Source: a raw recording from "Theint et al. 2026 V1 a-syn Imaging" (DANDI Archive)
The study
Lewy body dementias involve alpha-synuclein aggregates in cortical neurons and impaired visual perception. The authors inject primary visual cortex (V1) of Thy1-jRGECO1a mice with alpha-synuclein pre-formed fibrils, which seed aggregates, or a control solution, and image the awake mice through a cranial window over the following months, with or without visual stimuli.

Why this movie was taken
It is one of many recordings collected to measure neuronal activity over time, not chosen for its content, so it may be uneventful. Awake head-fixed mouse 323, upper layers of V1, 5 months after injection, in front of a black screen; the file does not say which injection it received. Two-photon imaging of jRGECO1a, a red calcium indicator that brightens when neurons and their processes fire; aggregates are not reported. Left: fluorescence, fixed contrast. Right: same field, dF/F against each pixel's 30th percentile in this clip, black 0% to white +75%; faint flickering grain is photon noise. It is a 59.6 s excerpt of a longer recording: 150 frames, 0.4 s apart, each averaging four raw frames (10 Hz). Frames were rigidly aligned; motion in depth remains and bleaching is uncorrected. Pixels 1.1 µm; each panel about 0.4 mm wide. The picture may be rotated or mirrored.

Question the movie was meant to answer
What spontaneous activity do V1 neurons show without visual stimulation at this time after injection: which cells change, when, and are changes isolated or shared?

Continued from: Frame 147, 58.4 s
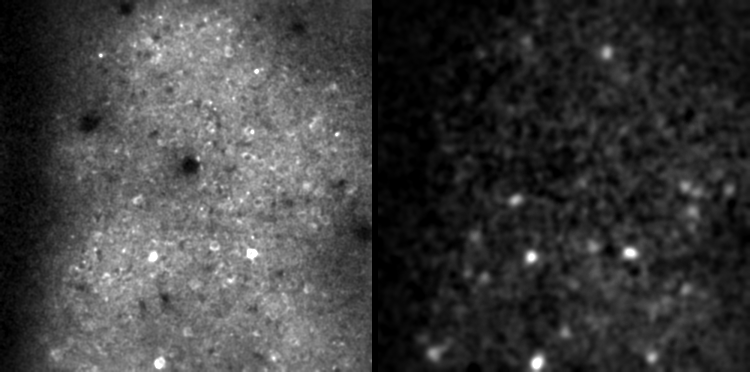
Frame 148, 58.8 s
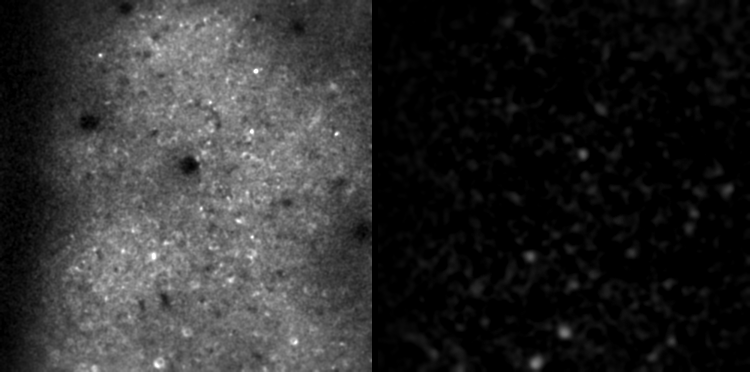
The shared event collapses within 0.4 s, leaving a few weakly active neurons over silent neuropil. Of the three neurons that saturated dF/F, one is almost back to baseline, a second is weakly raised, and the third stays moderately active with its ring visible again as cytoplasmic calcium falls. Their unequal decline suggests that bursts ended at different times or differed in strength. A soma about 45 µm from the third cell holds its modest signal while its surroundings darken, and a more distant one appears weakly for the first time in this event, so some spiking probably continues after common drive stops.

The strongest cells lose more than half their signal in one frame. In Thy1 lines jRGECO1a falls by half in 0.11 to 0.18 s (PMC6181368), so an abrupt end to spiking is enough to explain this. Stable puncta and the large vessel gaps change little, so a depth shift need not be invoked, although a small one cannot be excluded.

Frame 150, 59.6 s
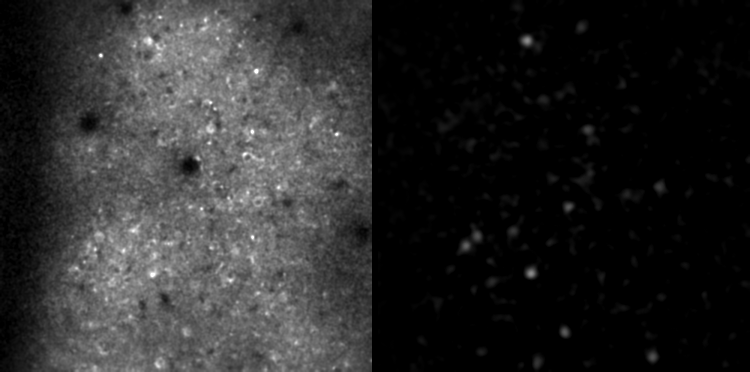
The network falls nearly silent for one frame, then a scattered set of neurons fires over quiet neuropil. At 59.2 s almost all somata have faded. One new cell far from the 58.8 s group is already active, and it strengthens at 59.6 s, when about ten others are raised. Two of these lie about 17 µm apart. The brightest in the lower half of the field sits about 18 µm from a cell active at 58.8 s and now quiet, another case of neighbours firing in turn. The soma that held its signal at 58.8 s nearly fades, then rebounds, which points to new spikes, while the ring-shaped cell of the last event stays weak.

With the large vessel gaps steady and neuropil near baseline, this looks like sparse firing without strong common drive, though slight depth motion could affect the weaker spots. The clip thus ends as it began, with separate, short-lived activity between brief shared events; it cannot say whether alpha-synuclein shapes this pattern.

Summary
In this patch of V1, upper-layer neurons fire short bursts that raise calcium, and jRGECO1a brightens until calcium is cleared, usually within one to three frames. Sparse, changing sets of neurons alternate with brief shared events, in which neuropil and scattered somata rise together, and with near-silences.

Shared events recur every few seconds: 1.2, 4.4-5.6, 6.8-8.4, 10.4, 14.0-15.2, 18.4, 23.2, 26.0, 27.6, 30.8, 31.6-32.0, 36.4-37.2, 44.8, 52.0, 54.8-55.6 and 58.0-58.4 s. The rises at 8.0, 14.8 and 31.6 s are the largest; those at 23.2 and 26.0 s are strongest in one half of the field. Most last under about 1.5 s, and their members change as they proceed. Neuropil sometimes leads the strong somata (6.8, 58.0 s), sometimes rises with them (31.6 s) and sometimes follows early cells (54.0-54.8 s). The longest quiet stretch runs from about 20.0 to 22.4 s, with short silences as deep at 1.6-2.0, 29.2-29.6 and 41.6-42.0 s. One neuron bursts strongly again and again, including 15.6-17.6, 44.8-47.6, 50.4 and 52.8-54.4 s. Recurrent input and arousal are possible drivers, but neither was measured. Running alone may not suffice: in darkness only 28% of such excitatory neurons respond to locomotion (PMC5030095). The clip ends with sparse firing.

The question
The movie answers this partly. Spontaneous activity is both isolated and shared. More than 200 distinct spots, mostly somata, brighten at least once, and their number fluctuates about twice as much as expected if each fired independently, rising with the neuropil (correlation about 0.6). Shared activity is therefore real in this clip. Isolated firing is clearest at 53.6 s, when one neuron saturates dF/F over near-baseline neuropil. The two signals can also part: at 34.0 s about eighteen somata are active over quiet neuropil, while at 18.4 s neuropil rises with few strong somata. Different cells usually lead successive events, though the dominant neuron and a few others recur.

Exact order and spike counts are hidden by 0.4 s averaging. Depth motion probably affects some rises (14.0-14.8, 31.6, 55.6 s), so their size is uncertain. A second clip from this mouse and one from another mouse also show brief field-wide neuropil rises, but their injections are unknown too, so nothing here can show an alpha-synuclein effect.

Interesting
First, one neuron is active in nearly a third of frames, far more than any other. It joins some neuropil rises (44.8 s), misses others (8.0, 52.0 s) and bursts almost alone at 52.8-54.0 s. Recruitment and solo firing may therefore be separable, perhaps through intrinsic bursting or input from outside this plane. I am confident it is the same cell; the cause is a guess. Population-coupling measurements and targeted patch recording would help.

Second, some neighbours fire in turn, then together (11.2-16.8, 56.4-57.6 s). A pair about 20 µm apart is well correlated, but across the field cells 25-50 µm apart are no more correlated than distant ones once the common signal is removed. Any local subnetworks are therefore probably few, or these groups stand out by chance. Faster imaging of the whole recording, then holographic stimulation of one member, would test it.

Third, neuropil rises need not be motion. Stable puncta dim at 14.0-14.4, 31.6 and 55.6 s, but over the clip their brightness does not follow the neuropil (correlation near 0). Small gaps do soften as neuropil brightens, which glow from outside the plane could also cause. Neuropil modulations in V1 are known to be coherent over distance (PMC5519560). I am fairly sure most rises contain real activity, less sure of their size. Pupil and running records, plus a calcium-insensitive fluorophore, would separate the two.

